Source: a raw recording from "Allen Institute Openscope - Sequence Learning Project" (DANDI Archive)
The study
Head-fixed mice on a running wheel passively watch three 2 s natural movie clips (A, B, C) while two-photon microscopy images four visual cortical areas at two depths each. It asks whether cortical neurons come to predict a learned sequence, and whether this is common to several areas.

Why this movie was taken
It is one excerpt of many, not chosen for its content, and may be uneventful. Awake male mouse 690567 (144 days; Cux2-CreERT2;Camk2a-tTA;Ai93(TITL-GCaMP6f)) has one earlier A-B-C training session on record. The excerpt starts 12 min into this session, at repeats 125-135 of 500. The plane is lateromedial visual cortex (LM), 253 µm deep. GCaMP6f in upper-layer excitatory neurons brightens when a cell fires. Left: fluorescence, fixed contrast. Right: the same field as dF/F over each pixel's median in this clip, 0% black to +42% white; flickering speckle is noise. Clips run back to back: A starts at 0.8 s, B at 2.8 s, C at 4.8 s, repeating every 6 s. Running ranges from still to about 80 cm/s (3 s means): still near 9-12, 33-42 and 57-59 s, fastest near 12-24 and 48-54 s. 142 frames over 59.32 s (about 0.42 s each), four raw frames averaged, motion-corrected by the authors, smoothed; bleaching uncorrected. Pixels 1.2 µm. Averaging hides fast timing; steady brightness is absent from dF/F.

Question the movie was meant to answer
Which cells, if any, change brightness, when, and is there any relation to the clips or to running?

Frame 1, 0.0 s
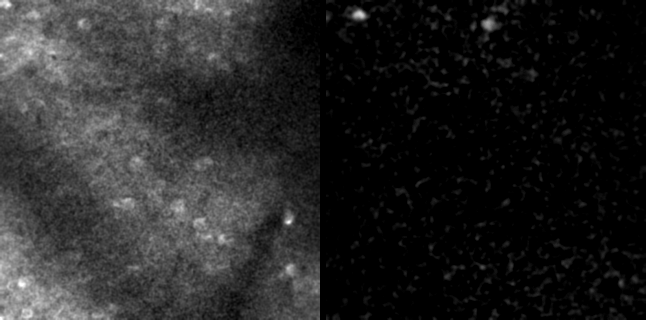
Excitatory neurons of upper-layer LM, a higher visual area fed largely by primary visual cortex, are mostly quiet here, with two of them active. When such a cell spikes, calcium enters through voltage-gated channels and binds GCaMP6f. The reporter brightens quickly and then fades over some hundreds of milliseconds, so a single frame can still carry spikes fired slightly earlier. Several somata appear as rings because the indicator fills the cytoplasm and is largely kept out of the nucleus. The haze between them is probably out-of-focus dendrites and axons, and the broad dark bands are probably shadows of overlying blood vessels.

In dF/F, two compact, soma-sized spots near the upper edge of the field stand well above their own medians, which points to recent firing. The bright cell beside the dark band at lower right barely registers there, so its brightness is steady and may reflect high expression or resting calcium. The close-up contains only noise-like speckle and no convincing soma.

Clip C is in its last 0.8 s, but one frame cannot tie these two cells to it. Repeats of A-B-C will test for clip-locked firing, and the changes between stillness and running will test for modulation by arousal or locomotion.

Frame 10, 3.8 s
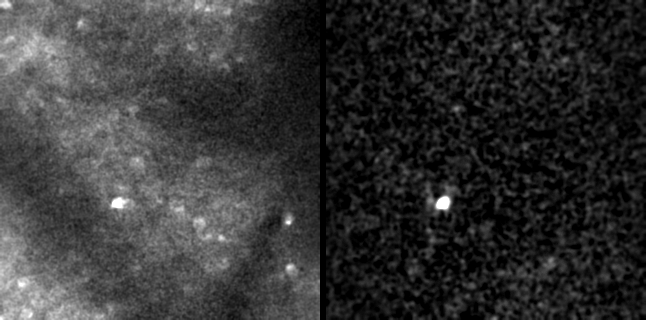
A few LM neurons fire as clip B begins, and one keeps firing while the others stop. The two cells active at the start dropped to near baseline by 0.8 s, as expected when spiking ends and calcium is pumped out and unbinds from GCaMP6f. No cell gave a clear transient in clip A. Two soma-sized spots then brighten together in the first frame of B, at 2.9 s, and a third on the right follows by 3.4 s. The upper-central soma is already at its peak at 2.9 s and is down to a trace now, which suits a brief burst driven by the clip's onset. The soma below and left of centre, dim at the start, keeps rising and now saturates the dF/F scale. In mouse cortex GCaMP6f signals typically halve within about 0.15-0.35 s (PMC4177405), so calcium from one early burst should already be declining and this cell probably kept spiking.

Sparse, staggered responses would suit neurons tuned to different features of the clip, but one presentation cannot exclude spontaneous firing. Clip B's return at 8.8 s is the test. The slightly raised speckle spans even the vessel shadows, so it is not evidence of population-wide firing.

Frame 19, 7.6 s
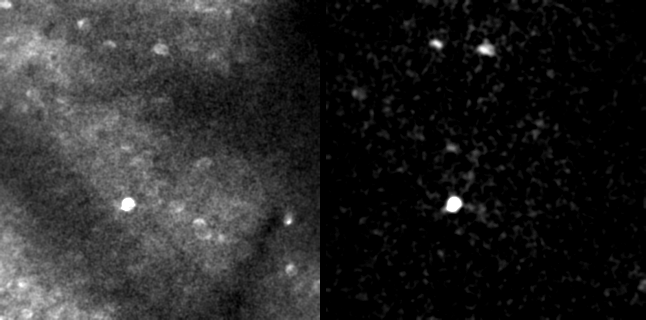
LM passes firing from one small set of neurons to another as the clips advance, and two touching neighbours are active at different times. The neuron bright in clip B is still strong at 4.2 s and falls to about a quarter of its peak by 5.0 s, when almost no cell is active. The saturated cell now is not that neuron but the one directly beside it, which brightens at 7.1 s, early in clip A. Both are dim somata at rest, and nearby landmarks have not shifted.

About 1.1 s into clip C, two cells near the upper left and one near the lower left brighten. A ring-shaped soma just below the centre follows 1.5 s into C, and more upper cells join just before C ends. One of these is still bright 0.8 s into clip A, so it probably kept or resumed firing, now with a second upper cell.

Mouse visual cortex commonly mixes neurons with different tuning, which could explain neighbours firing apart. Clip preference is still a guess: the first A showed no clear transient. Nothing here separates running from vision.

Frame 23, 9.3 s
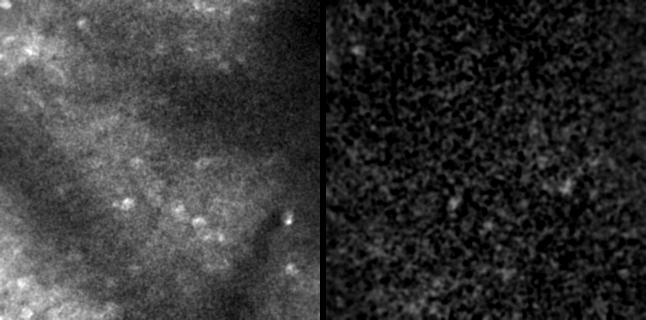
LM is falling quiet as clip A gives way to B, and the active group from A is not being replaced by a strong new one. The two upper cells stay bright until 8.0 s and weaken by 8.4 s. Their saturated companion holds near its peak to 8.4 s, late in A, and is down to about 40% of it now. That is slower than GCaMP6f usually fades, so its spiking probably tapered off across the clip change, or left a large calcium load to be pumped out.

Around 8.8 s, a soma near the lower edge and weaker spots to the right of centre brighten. Most are gone within 0.4 s, suggesting brief firing, though one faint patch persists. They straddle the clip change, so neither clip can be credited.

Both neurons that brightened within the first frame of the previous B are silent 0.5 s into this one, so neither gives an obligatory onset response. The quietening also coincides with the mouse becoming still, so clip content and running remain entangled. The raised grain spans vessel shadows, so it is not evidence of widespread firing.

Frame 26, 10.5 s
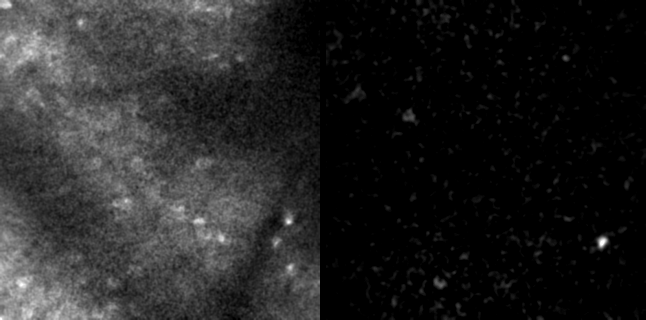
LM concentrates its strongest firing in one neuron late in clip B, while the mouse is still. This soma beside the vessel shadow at lower right is near baseline at 9.7 s, clear at 10.1 s and at the top of the dF/F scale now, 1.7 s into B. The continuing rise suggests sustained or repeated spiking. A ring-shaped upper soma glimmers at 9.7 s, peaks at 10.1 s and is gone now, consistent with a shorter burst. A small upper-right soma also brightens at 9.7 s and weakens. A few patches elsewhere are only faint.

The first B had a saturated neuron 1.0 s in; 0.9 s into this B, no cell is comparably active. That weakens a fixed, every-trial response at that phase, though stillness or trial-to-trial variability could explain the failure.

The background meanwhile dims by a similar absolute amount in vessel shadows and in tissue several times brighter. An added offset, probably light from the stimulus screen reaching the detector, explains that better than neuropil activity or focus, and it cannot produce the local rise in this cell.

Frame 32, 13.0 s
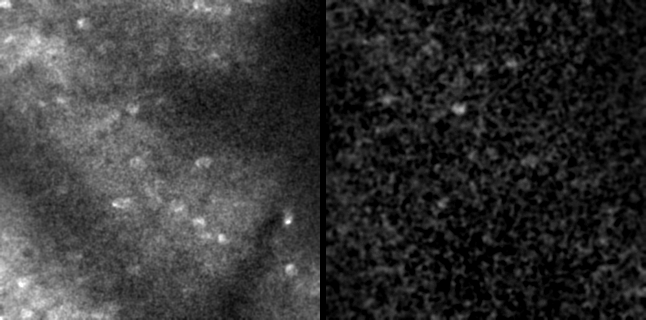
LM's late-B neuron stops firing as clip C begins, and activity stays sparse until a few other cells fire late in C. That neuron falls to about half by 10.9 s and is weak at 11.4 s, so its strong spiking probably ended around the clip change, with calcium clearance accounting for the tail.

At 12.2 s, 1.4 s into C, somata at the upper and lower edges brighten, then largely fade by 12.6 s, suggesting brief bursts. The stronger, longer-lasting group seen during the previous C does not return, which weakens a fixed response to C. At 13.0 s, just into A, an upper-central soma brightens with fainter companions. It sits where a soma peaked as the first B began, so the same neuron can probably fire at another clip's start, here less strongly.

The diffuse signal climbs from about 12.2 s, as the mouse starts running, but most of the rise also appears in the vessel shadows. Stray light from the screen can explain that part. A smaller extra rise in bright tissue leaves room for arousal-linked neuropil activity.

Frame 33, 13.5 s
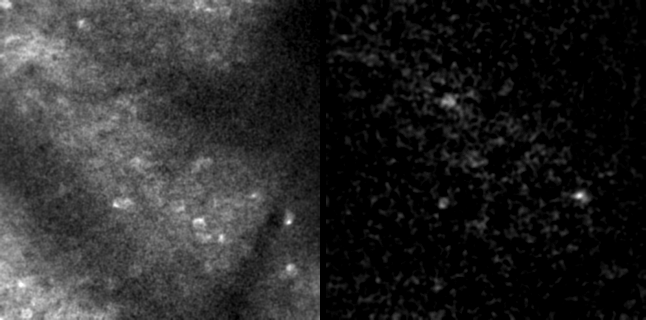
LM changes its bright cells 0.7 s into clip A. The upper-central soma that stood out at 13.0 s has fallen back towards baseline, as expected of GCaMP6f after a brief burst, and a more diffuse patch brightens just beside it. Stable landmarks show no matching sideways shift, so this is a different source, probably another cell or out-of-focus neuropil. A soma near the upper end of the lower-right vessel shadow, inconspicuous at 13.0 s, is now the strongest signal, well above its surroundings. A spike burst is the likeliest cause.

The diffuse signal falls by nearly the same amount in tissue and vessel shadows, so it looks like changing stray light from the screen and says little about focus or the network. The sharpness of resting somata flickers slightly from frame to frame, so a small focal contribution to the weakest patches remains possible as the mouse runs. Persistence of the new signal would favour firing. Neither clip A nor locomotion can yet be credited.

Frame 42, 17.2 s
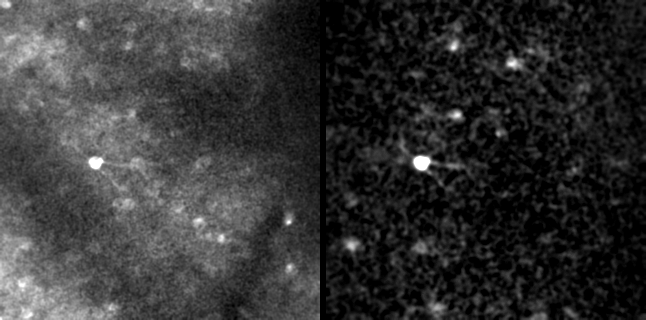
LM moves from near-silence to a cluster of active neurons around the change from B to C, and then one neuron fires far more strongly than the rest. The cell near the lower-right vessel shadow rises further at 13.9 s, 1.1 s into A, then falls to about a quarter by 14.3 s. Rising over two frames favours a burst over a passing focal change. Little is active at 14.7 s.

At 15.1 s, 0.3 s into B, the upper-central soma that peaked as the first B began brightens sharply again and has faded by the next frame, so it becomes a candidate for a B-onset response despite its silence in the second B. By 16.0 s others are active, and about eight spots stand out at 16.8 s, as C begins. One goes from moderate to saturated by 17.2 s, and its thin processes light up too. It probably fired an intense burst, with backpropagating spikes opening calcium channels in its in-plane dendrites. Stable neighbours make a focal shift unlikely.

The mouse was already running at 14.7 s, so running alone does not recruit this group. The previous B-to-C change had no comparable cluster, which argues against an every-trial response.

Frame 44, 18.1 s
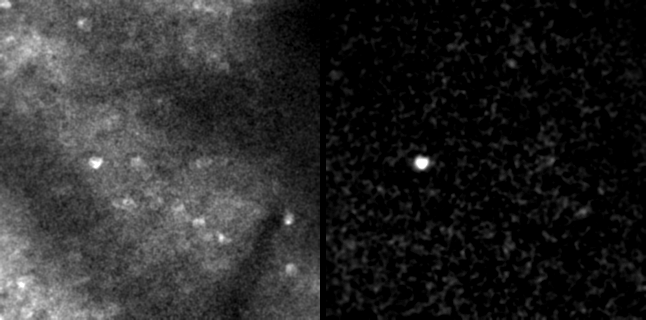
LM falls nearly silent about 1.3 s into clip C, leaving the intensely active neuron with its calcium load still clearing. Its soma stays saturated in dF/F, but its fluorescence is visibly weaker by 18.1 s, suggesting that the burst has ended or slowed. Its processes are no longer visible by 17.7 s. Thin dendrites have a high surface-to-volume ratio, so pumps usually clear them faster than the soma, although a slight focal change during running could also hide them.

The other cells active at 17.2 s mostly fade within one frame. One upper neuron lasts to 17.7 s and leaves only a trace; two weaker patches appear beside former sources at 17.7 s and are gone by 18.1 s, too brief to tell firing from movement. The background dims too, which may exaggerate the quietening.

The group active about 1.1 s into the first C is absent again, further weakening a reliable response, and the mouse is still running, so locomotion does not keep these cells firing.

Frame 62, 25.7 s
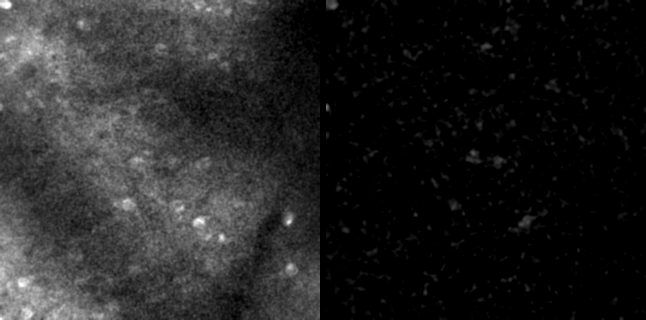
LM keeps its firing sparse and changing, but some neurons repeat earlier clip phases. The intensely active neuron is near baseline by 19.4 s, as its spiking stopped and pumps cleared its calcium. It stays quiet at 23.1 s, near the phase of its earlier burst, so that burst was not an every-trial response.

A soma left of the lower-right vessel shadow saturates at 18.5 s, late in C, and stays bright into A. At 19.8 s, 1.0 s into A, the soma by the shadow's upper end that fired 0.7-1.1 s into the previous A fires again. At 21.0 s, 0.2 s into B, the upper-central soma seen at 2.9 and 15.1 s brightens briefly, its third response in four Bs. A ring-shaped soma right of centre is strong 0.7-1.1 s into B. Just after C begins an upper-central soma saturates, and by 23.6 s an upper-right member of the previous early-C group follows. The ring-shaped soma below the centre is modestly raised 1.6 s into C, close to its first-C phase.

Now, 0.9 s into A, the A soma is silent although the mouse still runs. Failures need not mean no spikes: in this transgenic line most one- and two-spike events go undetected under typical population imaging (PMC8060029).

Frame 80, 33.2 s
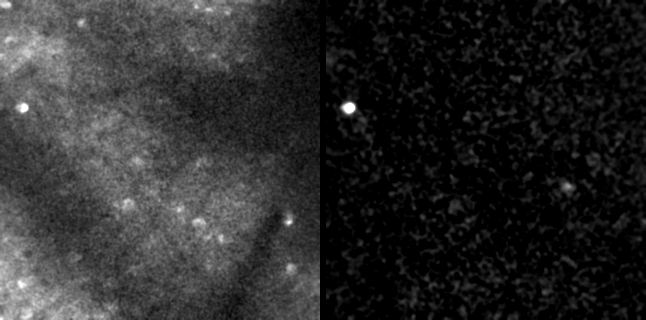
LM stays nearly silent through much of B and early C, then a few neurons fire strongly around the change to A. An upper-left soma and a central one brighten briefly at 27.8 s. At 30.3 s, 1.5 s into C, the ring-shaped soma just below the centre fires, matching its phase at 6.3 s. As C ends, the resting soma below and left of centre brightens, dips, and saturates dF/F from 31.6 to 32.0 s, so it must have fired again. It is the neuron that saturated early in A at 7.1-8.4 s. A central soma saturates briefly at 31.1 s.

Near the left edge, two somata are active at 32.0 s. One fades, while the other, bright since 31.6 s, saturates by 33.2 s, 0.4 s into B. It was barely visible at rest, so this is probably a large burst. Stable landmarks argue against a focal shift.

Neither strong cell was active 0.9 s into the previous A, so a reliable response to A is doubtful, although the first has now fired twice at the C-to-A change. Both fire as running slows towards stillness, so fast running is not required.

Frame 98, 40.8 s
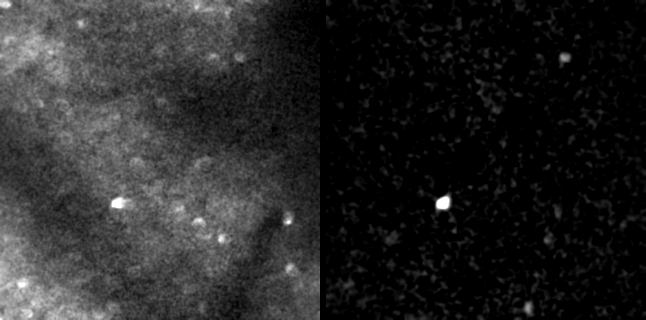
LM falls almost silent late in B and in the following C, then several neurons fire although the mouse stays still. The saturated cell near the left edge is down to a trace by 34.5 s, so its burst had probably ended and its calcium cleared. Just after A begins, a small upper-right soma brightens, and its neighbour joins it at full scale at 37.4 s before both fade. At 39.1 s, 0.3 s into B, the upper-central B-onset soma brightens briefly, its fourth response in seven Bs and its first during complete stillness. The upper-right soma brightens again from 39.5 to 40.8 s, suggesting renewed spiking; its local rise exceeds the field-wide offset.

By 39.5 s, 0.7 s into B, the left member of the touching pair saturates, with a faint line above it that may be a dendrite. It is the neuron that fired through the first B. Its larger signal at 40.8 s implies continued firing.

That neuron was quiet 0.4 and 1.7 s into the previous B, also during stillness, so running state alone does not explain its variability. Each member of the pair has now repeated its own phase: the left in B, the right at the C-to-A change.

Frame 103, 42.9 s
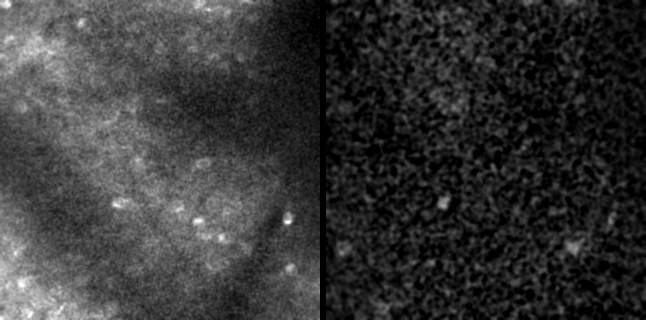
LM recruits no clear new neuron during clip C and mostly clears calcium left from B. The saturated soma drops by about a third by 41.7 s, then stays moderately bright until 42.5 s and is weaker at 42.9 s. Ending of the strongest firing explains the first fall; the slow stretch suggests further spikes or the long tail of a large calcium load, and these data cannot separate them. The upper-right cell and a weaker lower-edge source are near baseline by 41.2 s, so their firing had probably already stopped.

A resting soma to the right of the vanished group's midline glimmers at 42.5 s, and at 42.9 s, 0.1 s into A, a different source just beside it brightens, with a weaker patch near the lower left. The field-wide rise at this moment reaches the vessel shadows with over half its strength in tissue. Much of it is therefore probably screen light, while the extra part in tissue could be arousal-linked neuropil activity as stillness ends around 42 s. The weak signals are too small to call firing.

The quiet C again shows that no large group answers this clip every time.

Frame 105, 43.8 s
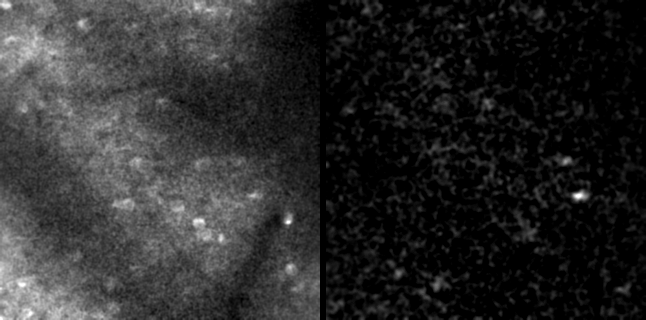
LM fires two neighbouring neurons in sequence during the first second of clip A, close to the upper end of the lower-right vessel shadow. One brightens 0.5 s into A and weakens slightly by 43.8 s. The soma below it goes from a weak signal to near the top of the dF/F scale within one frame, and now stands out in fluorescence where it was inconspicuous. A spike burst is the likeliest cause. The diffuse signal drops in tissue and vessel shadows together, as stray screen light would, and cannot create this local rise.

The weak sources at 42.9 s largely vanish within 0.4 s, which suits very brief firing or small movements better than sustained activity.

The lower soma is at the position that fired at 13.5-13.9 and 19.8 s, each time 0.7-1.1 s into A. This is its third response in eight As, always at this phase and never seen at another, so it is a good candidate for an A-preferring neuron with variable gain. All three came as the mouse ran, but it stayed silent during A at 25.7 and around 31.6 s, also during running, so running is at most permissive.

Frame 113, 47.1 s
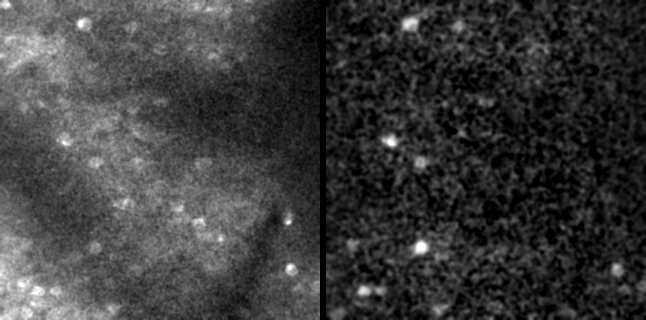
LM passes through brief signals in A and B, then brightens in about eight places just after C begins. The A soma is back near baseline by 44.2 s, which fits GCaMP6f, whose signal can halve within about 0.15-0.35 s (PMC4177405). A central soma saturates late in A, at 44.6 s. At 45.0 s, 0.2 s into B, the upper-central B-onset soma saturates and is weak by the next frame. This is its fifth response in eight Bs, always within about 0.4 s of onset, so a brief burst driven by the start of B is now the best reading. A soma below and to its left, also active early in B at 15.1 s, fires with it.

Late in B, a lower-right soma brightens with a thin process, probably from spiking that spreads into a dendrite. It has partly faded by 47.1 s, when separate somata along the left side and at upper left brighten together.

Several of these lie exactly where cells brightened at the B-to-C change at 16.8-17.2 s, also during running, so part of one group has probably returned. Shared input could recruit it. Its absence at 23.1 s, while running too, shows that neither the clip nor running suffices.

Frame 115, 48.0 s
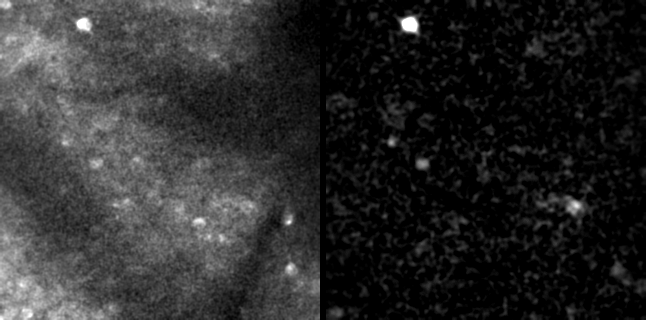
One LM neuron near the upper left fires an intense burst 0.7 s into clip C while most of the group fades. Its soma goes from moderate at 47.1 s to saturated at 47.5 s, and branching dendrites light up out to the edge of the field. Probably backpropagating spikes opened dendritic calcium channels; a focal shift might expose the branches, but would hardly brighten this soma so strongly. By 48.0 s the branches are gone and the soma is still saturated, as expected if thin dendrites clear calcium faster, though the background also dims.

A ring-shaped soma on the left saturates at 47.5 s and then weakens, while its upper neighbour declines throughout. The lower-left cells largely vanish within a frame, so brief firing or focus remain possible for them. The diffuse new patch by the lower-right vessel shadow is equally uncertain.

The upper-left neuron is not the one that burst 0.4 s into C at 17.2 s. That earlier neuron is the left ring-shaped soma, so it has fired strongly early in C twice, now without visible dendrites. Its silence at 23.1 s and in the quiet C at 40.8-42.8 s shows that the response is not made on every presentation.

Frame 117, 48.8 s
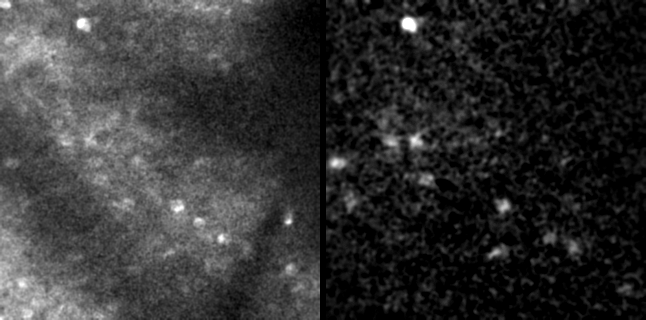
A second LM neuron, just below the centre of the field, fires a strong burst 1.6 s into clip C, while the upper-left neuron stays highly active. The new soma goes from near rest to saturated within one frame, and its neighbours hold their places, so a spike burst is much likelier than a focal shift. By 48.8 s it still has about 60% of its fluorescence rise, an ordinary decline for GCaMP6f. It is the ring-shaped soma that fired 1.5 s into C at 6.3 and 30.3 s, and more weakly at the same phase at 24.4 s. It has therefore responded in four of eight full Cs at nearly the same moment, which suggests that it prefers something late in this clip. The upper-left soma is still saturated in dF/F but slightly weaker in fluorescence, consistent with its burst having slowed.

The left ring-shaped soma and the patch by the lower-right vessel shadow are greatly reduced by 48.4 s. As clip A starts, scattered weak spots appear together. One borders an area below its median, so movement as the mouse enters its fastest running could produce some of these spots. They are not good evidence for a response to A.

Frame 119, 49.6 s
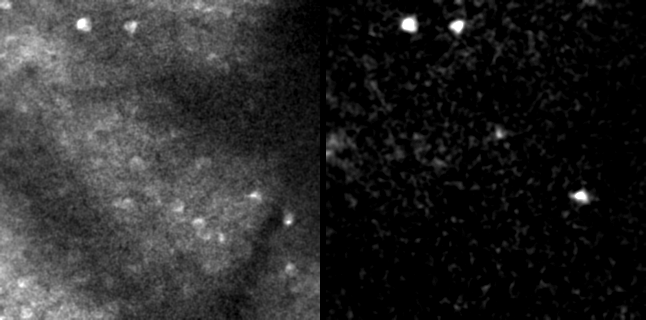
LM drops its scattered weak signals during the first 0.8 s of clip A, leaving a few strongly active neurons. The weak spots at 48.8 s mostly fade by 49.2 s, too briefly to tell short firing from movement.

Beside the upper-left neuron, a second soma rises from near baseline to saturation by 49.2 s and holds, so it probably fired a burst with continued spiking. The upper-left soma also stays saturated about 2 s after its burst, and its fluorescence climbs slightly between 48.8 and 49.6 s, so further spikes are probably maintaining its calcium.

The soma near the upper end of the lower-right vessel shadow is weak at 49.2 s and saturated at 49.6 s, and clearly visible in fluorescence. Its steady neighbours make firing likelier than focus. It is the same soma that fired at 13.5-13.9, 19.8 and 43.8 s, so it has now responded in four of nine As, each time at about 0.7-1.1 s into the clip. All four fell in running periods, while some As during running drew nothing. That pattern supports an A-preferring neuron whose gain may rise with running, without showing that running is the cause.

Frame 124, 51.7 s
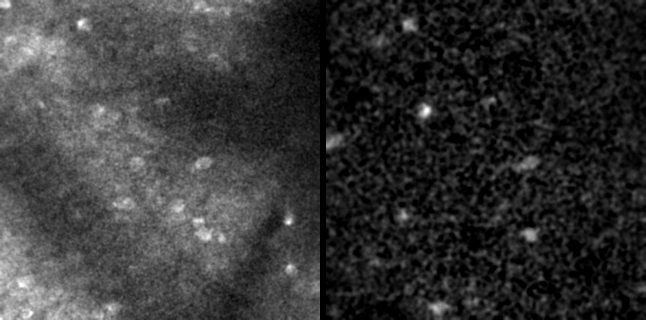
LM switches active cells around the change from A to B: the neurons strong in A fall away and a row of three somata above and left of centre takes over. The upper-left pair stays saturated to 50.1 s, then drops. The second cell is nearly gone by 50.9 s, while the first holds at about a third to a half of its peak into B, so some spiking probably continues there.

The A soma near the lower-right vessel shadow is still about two-thirds of its peak at 50.1 s and nearly gone at 50.5 s, when a separate weak source appears beside it. That decline is within the range of GCaMP6f, so firing remains the better explanation.

The row appears together at 50.9 s, 0.1 s into B. Its middle member is the upper-central B-onset soma, responding for the sixth time in nine Bs, which makes the clip's start a likely cause for that cell. The right cell vanishes by 51.3 s and the middle by 51.7 s, while the left rises and stays bright, suggesting continued spiking.

By 51.7 s a ring-shaped soma right of centre is raised above its surroundings, as at a similar phase of B at 21.5-21.9 s. The field-wide rise is probably mostly stray screen light.

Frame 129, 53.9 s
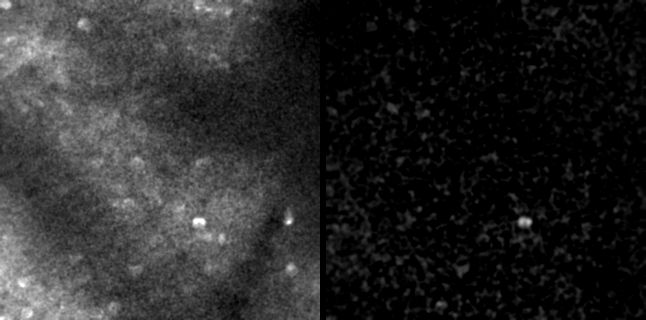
One LM neuron, the left cell of the row that brightened at the A-to-B change, carries the strongest activity through clip B and then stops around the change to C. It weakens slightly at 52.2 s and saturates at 52.6 s, so it probably fired again rather than just clearing old calcium. It then falls to a weak signal by 53.4 s and is nearly gone by 53.9 s.

The ring-shaped soma right of centre stays raised to 52.6 s although the diffuse signal falls around it, which favours firing. An upper soma brightens only at 52.2 s, so a brief burst and movement remain equally possible. The upper-left neuron keeps a modest signal until 53.4 s, long after its burst, so it probably kept firing at a low rate.

In C, a resting soma below and right of centre brightens from 53.4 s and is the only clear signal 1.1 s into the clip. Spiking is likely because the field dims meanwhile. The early-C group of 47.1 s does not return despite running, so its members do not respond to every C.

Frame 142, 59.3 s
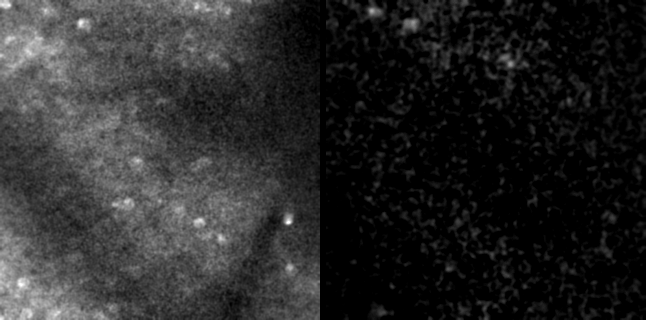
LM keeps handing brief firing from one neuron to another, with a last B-onset response before a few upper cells become weakly active. At the end of C, the soma below and right of centre persists as its neighbour, which also saturated late in C at 18.5 s, saturates; a spike burst is likeliest, and its fade over the next 0.8 s suits GCaMP6f. A source cut off by the upper field edge is strong at 55.5 s and again at 58.1 s.

Late in A almost nothing fires. At 57.2 s, 0.4 s into B, the upper-central soma brightens clearly, its seventh onset response in ten Bs, as running gives way to stillness. At 57.6 s the right member of the touching pair below and left of centre brightens, then fades by 58.5 s.

Two upper-left somata, with weaker companions, brighten 0.5 s into the final C. One is the neuron that burst early in C at 47.5 s, and an upper-right companion was active early in C at 17.2 and 23.6 s. Overall, this minute shows sparse, variable firing in which most cells appear irregular, but a few repeat one clip phase: the start of B, about 1 s into A, or late in C.

